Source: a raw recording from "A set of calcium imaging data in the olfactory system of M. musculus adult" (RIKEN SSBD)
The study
In vivo two-photon calcium imaging of the adult mouse olfactory system (sensory neuron cell bodies, their glomerular axon terminals, mitral/tufted cells), comparing activity during nasal airflow and during odors.

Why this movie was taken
It is one trial of a series on mechanosensory (airflow) responses. It shows olfactory sensory neuron cell bodies in the epithelium, expressing GCaMP (variant not recorded; brighter when calcium rises), during artificial sniffing (inferred, one cycle per 0.6 s), then probably an unnamed odor. Site and odor use are inferred from a folder name. Stimulus times are not recorded; odor onset is inferred at about 49 s from other sampled trials of the series. Both panels show the same 509 x 24 µm strip, 0.66 µm per pixel. Top: gray fluorescence, lightly smoothed. Bottom: dF/F against the mean of 42-47 s, blurred 3 µm: black no change, red +18%, yellow +48%, white +90% or more, blue -15%, cyan -30%. 282 frames, 0.106 s apart, each the mean of 3 scans, cover 30.0-59.8 s of a 60 s recording. No motion or bleaching correction; airflow may move the tissue.

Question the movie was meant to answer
Does fluorescence in the cell bodies change during artificial sniffing or around the presumed odor period, and if so where and when?

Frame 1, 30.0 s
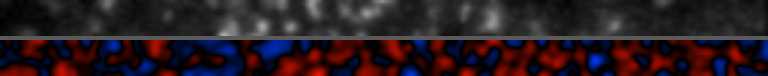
The strip crosses the olfactory epithelium of a living mouse, where sensory neuron cell bodies sit packed between supporting and basal cells. Each neuron sends a dendrite to the mucus surface, ending in cilia, and an axon to a glomerulus in the bulb. From other work, each mature neuron expresses essentially one odorant receptor. Binding drives Golf and adenylyl cyclase III, cAMP opens CNG channels, and calcium entry with a chloride current depolarizes the cell; spikes then open voltage-gated calcium channels in the soma, where GCaMP would report it. Some receptors also respond to pressure through the same cAMP cascade, so airflow alone can excite some neurons. The trial asks whether inferred sniff cycles, then a probable odor, raise somatic calcium, and in which cells.

At this moment the neurons show no coordinated response. Resting GCaMP signal is uneven: separate somata, most crowded left of the strip's middle, stand out against dim tissue, probably reflecting differences in expression, depth or resting calcium. The dF/F map mixes small rises and falls at about cell size or below, not confined to the bright somata, which fits photon noise or slight tissue movement better than firing. One frame cannot exclude weak airflow-driven activity.

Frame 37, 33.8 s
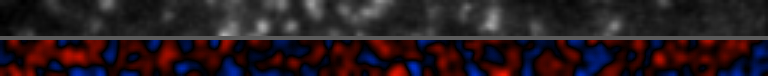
The epithelium pulses with the presumed sniff cycle, but no neuron builds up a lasting rise in somatic calcium. Over these six or so cycles the whole strip brightens and dims about every 0.6 s, by about ±1.5% on average and ±3% in the dim tissue at the far right. A round soma in the middle of the crowded group and its neighbour swing further, by about ±5-7%, in step with the tissue, while the bright isolated soma to their right swings by a similar amount in the opposite direction. The brief rise of cells in the crowded group during the first second belongs to this rhythm rather than to the tail of a calcium transient.

The cells split into those in step and those exactly opposite, with almost nothing between. That favours airflow rocking the tissue slightly through focus, so that some somata enter the plane as others leave it; calcium reported by slow GCaMP should lag the airflow. In other work the sensory neurons are held to be sensitive to air pressure [PMC8007577], so a small sniff-locked calcium signal could still be buried under the movement.

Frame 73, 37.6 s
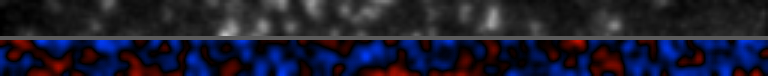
The sensory neurons still show no calcium response of their own through about six more presumed sniff cycles, while the tissue keeps pulsing with the airflow at unchanged strength. The round soma in the crowded group and the bright isolated soma continue to swing in opposite directions by about ±5-8%. Averaged over whole cycles, the strip stays within about 0.6% of baseline, so the neurons are neither silenced nor excited together. If airflow opens CNG channels in some cilia, the calcium that follows does not accumulate in these cell bodies.

The one sharper event, near 35.7 s in dim tissue at the strip's edge left of the crowded group, reaches about +35% and is back at baseline within about 0.1 s. A somatic GCaMP transient would decay over several moments, so this is photon noise rather than a neuron firing. The labelled cells keep their positions and relative brightness.

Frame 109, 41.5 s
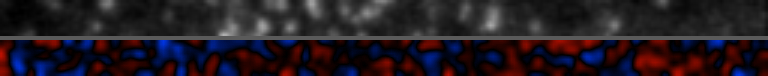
The sensory neurons stay near rest through about six more presumed sniff cycles, and the airflow-locked pulsing continues without growing or fading. Its steadiness is informative: a receptor-driven response would be expected to adapt or build up over a dozen cycles, whereas a mechanical displacement repeats unchanged. The bright isolated soma reads high when the surrounding tissue reads low and the reverse, so its apparent rise near 37-39 s is part of that opposition rather than a small calcium transient. Averaged over whole cycles it stays within about 2% of baseline.

A top-edge soma at the left end, which had sat about 5-10% below its later level, comes up to near baseline around 38-40 s while dim tissue close by falls slightly. Opposite changes in neighbours suggest a small local shift of the tissue more than a slow rise in calcium. The other labelled somata, including the crowded group, keep their places and relative brightness.

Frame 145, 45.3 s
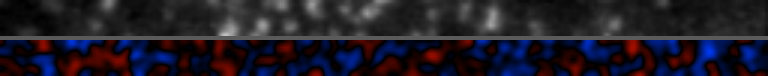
The sensory neurons remain at rest through about six more presumed sniff cycles, and no soma shows a calcium rise beyond the airflow-locked pulsing and noise. The pulse keeps the same size, about ±3% in the dim far-right tissue and ±5-7% in the cells that swing most, so nothing in the epithelium is visibly adapting or building toward a response. The strongest dF/F patches, such as those at 42.1 and 43.4 s toward the right end, lie in dim tissue and fade or move within about 0.1 s, too fast for a somatic GCaMP transient.

Most of this interval also supplies the baseline, so dF/F must average near zero here: steady airflow-driven calcium would be subtracted away, and only changes within the window, such as the sniff rhythm, can show. The neurons are therefore stable rather than proven silent, giving a level reference just before the inferred odor onset at about 49 s.

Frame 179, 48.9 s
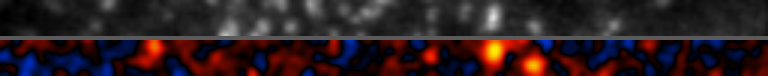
A few sensory neurons now show the first convincing rise in somatic calcium. Until about 48.6 s they only follow the sniff pulse; then, within about 0.2 s, the bright isolated soma and a dimmer soma about 25-30 µm to its right climb, reaching roughly +50% and +40% by 48.9 s. A spot at the strip's edge far to the left rises just as early, to about +20% at 48.7 s and nearly +30% by 48.9 s, and is probably a weakly labelled neuron cut by the edge. These rises are several times larger than the airflow-linked swing, and the bright soma and its neighbour go up together, unlike the opposed movement pattern, so calcium entry explains them better than tissue movement.

The same cells rise within about 0.2 s of this time in three sister trials, as a timed stimulus would produce, though odor and a change in airflow cannot be told apart. Probably a ligand has opened CNG channels in their cilia, and the resulting spikes are opening somatic calcium channels. Most labelled somata, including the crowded group, stay near baseline, as expected if only some receptors bind the odor. A faint soma left of the bright one is only beginning to rise.

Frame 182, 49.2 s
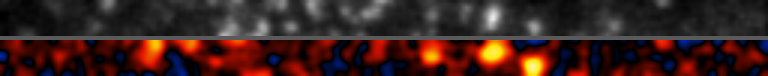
Calcium keeps climbing in the same few sensory neurons, so the response is real and confined to particular cells. Between 48.9 and 49.2 s the bright isolated soma goes from about +45% to +60-65% and its right-hand neighbour from about +40% to nearly +70%. The faint soma about 40 µm left of the bright one doubles to nearly +40% and now counts as a responder. All three hold their positions, which argues against tissue slipping into focus.

Spikes are probably opening somatic calcium channels faster than pumps clear the calcium. The faint cell starts about 0.1-0.2 s after the bright one, and sister trials show a similar lag, so it is probably a property of that neuron, such as weaker odor binding or later spiking, rather than noise. The rise so far fits within about half a presumed sniff cycle, so it could be one inhalation's worth of stimulus.

The far-left spot strengthens past +40% and a second edge spot about 20 µm to its right begins to rise. Only small rises appear at the margins of the crowded group, consistent with receptor selectivity.

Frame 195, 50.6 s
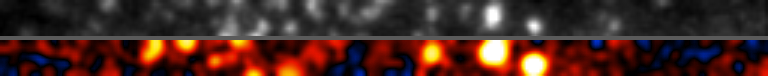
The odor-responsive neurons build up calcium over roughly two presumed sniff cycles. The bright isolated soma reaches the map's +90% ceiling by about 49.5 s and its right-hand neighbour by about 49.8 s, which hides any sniff-by-sniff steps above that level. Spike-driven entry probably still outpaces clearance. The faint third soma climbs too, to about +75-85%, with dips near 49.8 and 50.5-50.6 s. Those dips come about one sniff cycle apart, when the surrounding tissue brightens, so airflow-linked movement explains them better than adaptation or weaker drive.

The far-left spot reaches about +55-60% and the second spot about 20 µm to its right climbs to a similar level. Their persistence favours weakly labelled responding cells, although both touch the strip's edge. More cells are now recruited at the left and lower margins of the crowded group: two edge spots near +40% and a dim patch near +30%. The round soma in the middle of the group starts later than the others, reaching only about +20-30%, and still swings with the sniff cycle. Most bright somata of the group stay near baseline.

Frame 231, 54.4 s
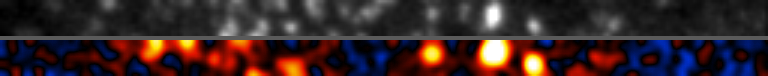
The odor-responsive neurons pass their peak in this interval, while one neuron in the crowded group is only now building its response. The bright isolated soma stays above the map's +90% ceiling, but its raw fluorescence peaks near 51.6 s and then eases. Its right-hand neighbour peaks at about 51-51.5 s and has lost nearly a third of its raw brightness by 54 s. The faint soma slides from about +80% to +55%, and the spots at the crowded group's margin turn over near 51-52 s. So many cells turning within about a second suggests that the odor supply is weakening, although CNG-channel desensitization could begin at a similar time; in other work, calcium-calmodulin mediates rapid adaptation of this channel [PMC12549891].

The round soma in the middle of the crowded group does the opposite, rising slowly from about +20% near 50.6 s to about +40% by 54.4 s. A neuron with later or slower drive, or slower calcium clearance, would behave this way. The two far-left spots peak near 52.5 s, at about +60% and +70%, and persist. Dim far-right tissue keeps pulsing by about ±3% around baseline, with no sustained fall that would indicate inhibition or bleaching.

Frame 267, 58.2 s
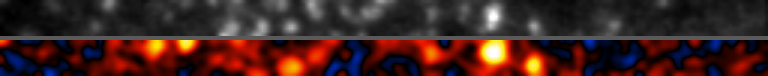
Calcium is now falling in nearly all the responders, at different rates. Averaged over the sniff pulse, the bright soma's right-hand neighbour drops from about +90% to just over +50% and the faint soma from about +55% to nearly +40%. The brightest cell still reaches the map's ceiling, but its raw fluorescence and its unsaturated rim decline too. The two far-left spots ease from about +55% to +40% and from about +65% to +50%, and the weak responders at the crowded group's margin fall by about half or more. Pumps and exchangers are probably outpacing weakening spike-driven entry, through odor clearance, CNG-channel desensitization or both; the unrecorded odor offset leaves these unseparated.

The round soma in the middle of the crowded group is the exception. It levels off near +40% and loses very little, so it is now a convincing, slow responder. Because it holds, and non-responding somata stay near baseline, bleaching or a shared focus shift cannot explain the decay in the others. Differences in receptor binding, spiking or calcium handling between cells might. The far-right tissue goes on pulsing with the airflow around baseline.

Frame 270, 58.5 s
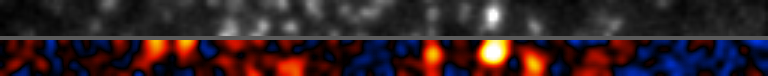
The responding neurons keep their calcium raised late in the presumed odor response, and nothing over this third of a second shows a new change in firing. The brightest soma stays at the map's +90% ceiling. The round soma in the middle of the crowded group holds near +45-50% through 58.4 s, then reads about +25% at 58.5 s. One far-left spot and the bright cell's right-hand neighbour also read lower at 58.5 s, and dim tissue at the far right falls about 3% below baseline at the same moment. The same step has recurred every presumed sniff cycle since before the odor period, so airflow rocking the tissue through focus explains it better than abrupt calcium clearance, which GCaMP would report over hundreds of milliseconds.

The faint third soma changes little, staying at about +35-40%. Half a presumed sniff cycle is too short to show the slow decline of the responders against this pulse.

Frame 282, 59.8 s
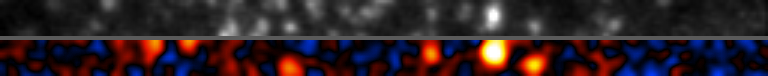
The main responding neurons end the recording with calcium still raised: about eleven seconds after the rise began, none has returned to baseline. The brightest soma stays at or near the map's +90% ceiling, its right-hand neighbour is at about +45%, the faint third soma at about +30-40%, and the far-left spots average about +35-40%. Only the weakest responder, at the crowded group's left margin, is nearly back at rest. Lingering odor drive, slow clearance or both could sustain the others.

The round soma in the middle of the crowded group still averages about +35%, swinging between about +24% and +45% with each presumed sniff. The far-left spots vary in step, and dim tissue at the far right is low at 58.5, 59.1-59.3 and 59.7-59.8 s, about 0.6 s apart. The brightest cell does the reverse, reading lowest at 59.4 s when the tissue is highest. This opposition has the same timing as before the odor period, so movement through focus explains it better than sniff-locked firing, although a small calcium part cannot be excluded. The selective, lasting odor-period rise is the trial's clear calcium response.

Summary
Olfactory sensory neurons convert odor binding, and in some cells airflow pressure, into cAMP-gated current in their cilia. The resulting spikes probably admit the somatic calcium that GCaMP reports here. From 30.0 s to about 48.6 s, through about 30 presumed sniff cycles, fluorescence pulsed every 0.60 s, by about ±1.5% over the strip and ±5-7% in a few somata, but no labelled soma showed a lasting calcium rise. At 48.7-48.9 s a bright isolated soma, a neighbour 25-30 µm away and a spot at the strip's far-left edge rose together; a fainter soma about 40 µm away on the other side followed 0.1-0.2 s later. The first two passed +90% by 49.5-49.8 s and the faint one reached about +80%. A second far-left spot and several spots at the crowded group's margin joined more weakly; most labelled cells did not clearly respond. Most responders peaked near 51-52.5 s and then declined at different rates, while one round soma in the middle of the crowded group rose slowly to about +40% near 55 s and barely fell. At 59.8 s none of the main responders had returned to baseline. Falling odor supply, desensitization and calcium extrusion probably shape these declines.

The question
Yes, in two different ways. During artificial sniffing, fluorescence changes rhythmically from the first seconds, in dim tissue as well as somata, at the presumed sniff period. Cells are either in step with the tissue or exactly opposite, with almost no intermediate timing, and the pattern is unchanged by the odor period and repeats in three sister trials. This fits airflow rocking the tissue through focus better than slow GCaMP calcium signals, but it does not exclude a small airflow response; steady activity would also be subtracted with the baseline. Around the presumed odor period, from 48.7-48.9 s to the end, fluorescence rises strongly in a small set of fixed cells while most neighbours stay near baseline. The same cells rise within about 0.2 s of the same time in the sister trials, so the response is stimulus-timed. Without stimulus records, odor as the cause remains an inference.

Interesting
1. Responders follow different time courses: from its peak to the end, the right-hand neighbour loses about three quarters of its raw rise, the faint soma more than half, the far-left spots a little under half, and the slow round soma very little. The brightest cell also declines in raw fluorescence, hidden by the map's ceiling. Receptor affinity, adaptation, calcium handling or GCaMP saturation could explain this. I am fairly sure of the differences, not their cause. Trials at several concentrations, with logged odor offset, would test it.

2. Resting brightness does not predict response: the faint soma and the dim far-left spots respond clearly, whereas most of the brighter crowded cells do not. This probably reflects receptor identity, but high resting calcium or out-of-focus light could mask responses in bright cells. I am moderately sure. Other groups have mapped odor tuning of such cell bodies in the epithelium [PMC7335155]; an odor panel, then forskolin to raise cAMP directly, would separate unresponsive from unstimulated cells.

3. The sniff rhythm looks mechanical: the bright soma dims when its surroundings brighten, with no delay beyond that reversal. In the olfactory bulb, the axon terminals of these neurons do show sniff-locked GCaMP signals [PMC7378796], so a real component may lie beneath. I am fairly confident that movement dominates. A calcium-insensitive reference label, recorded airflow and varied sniff rates would separate the two.

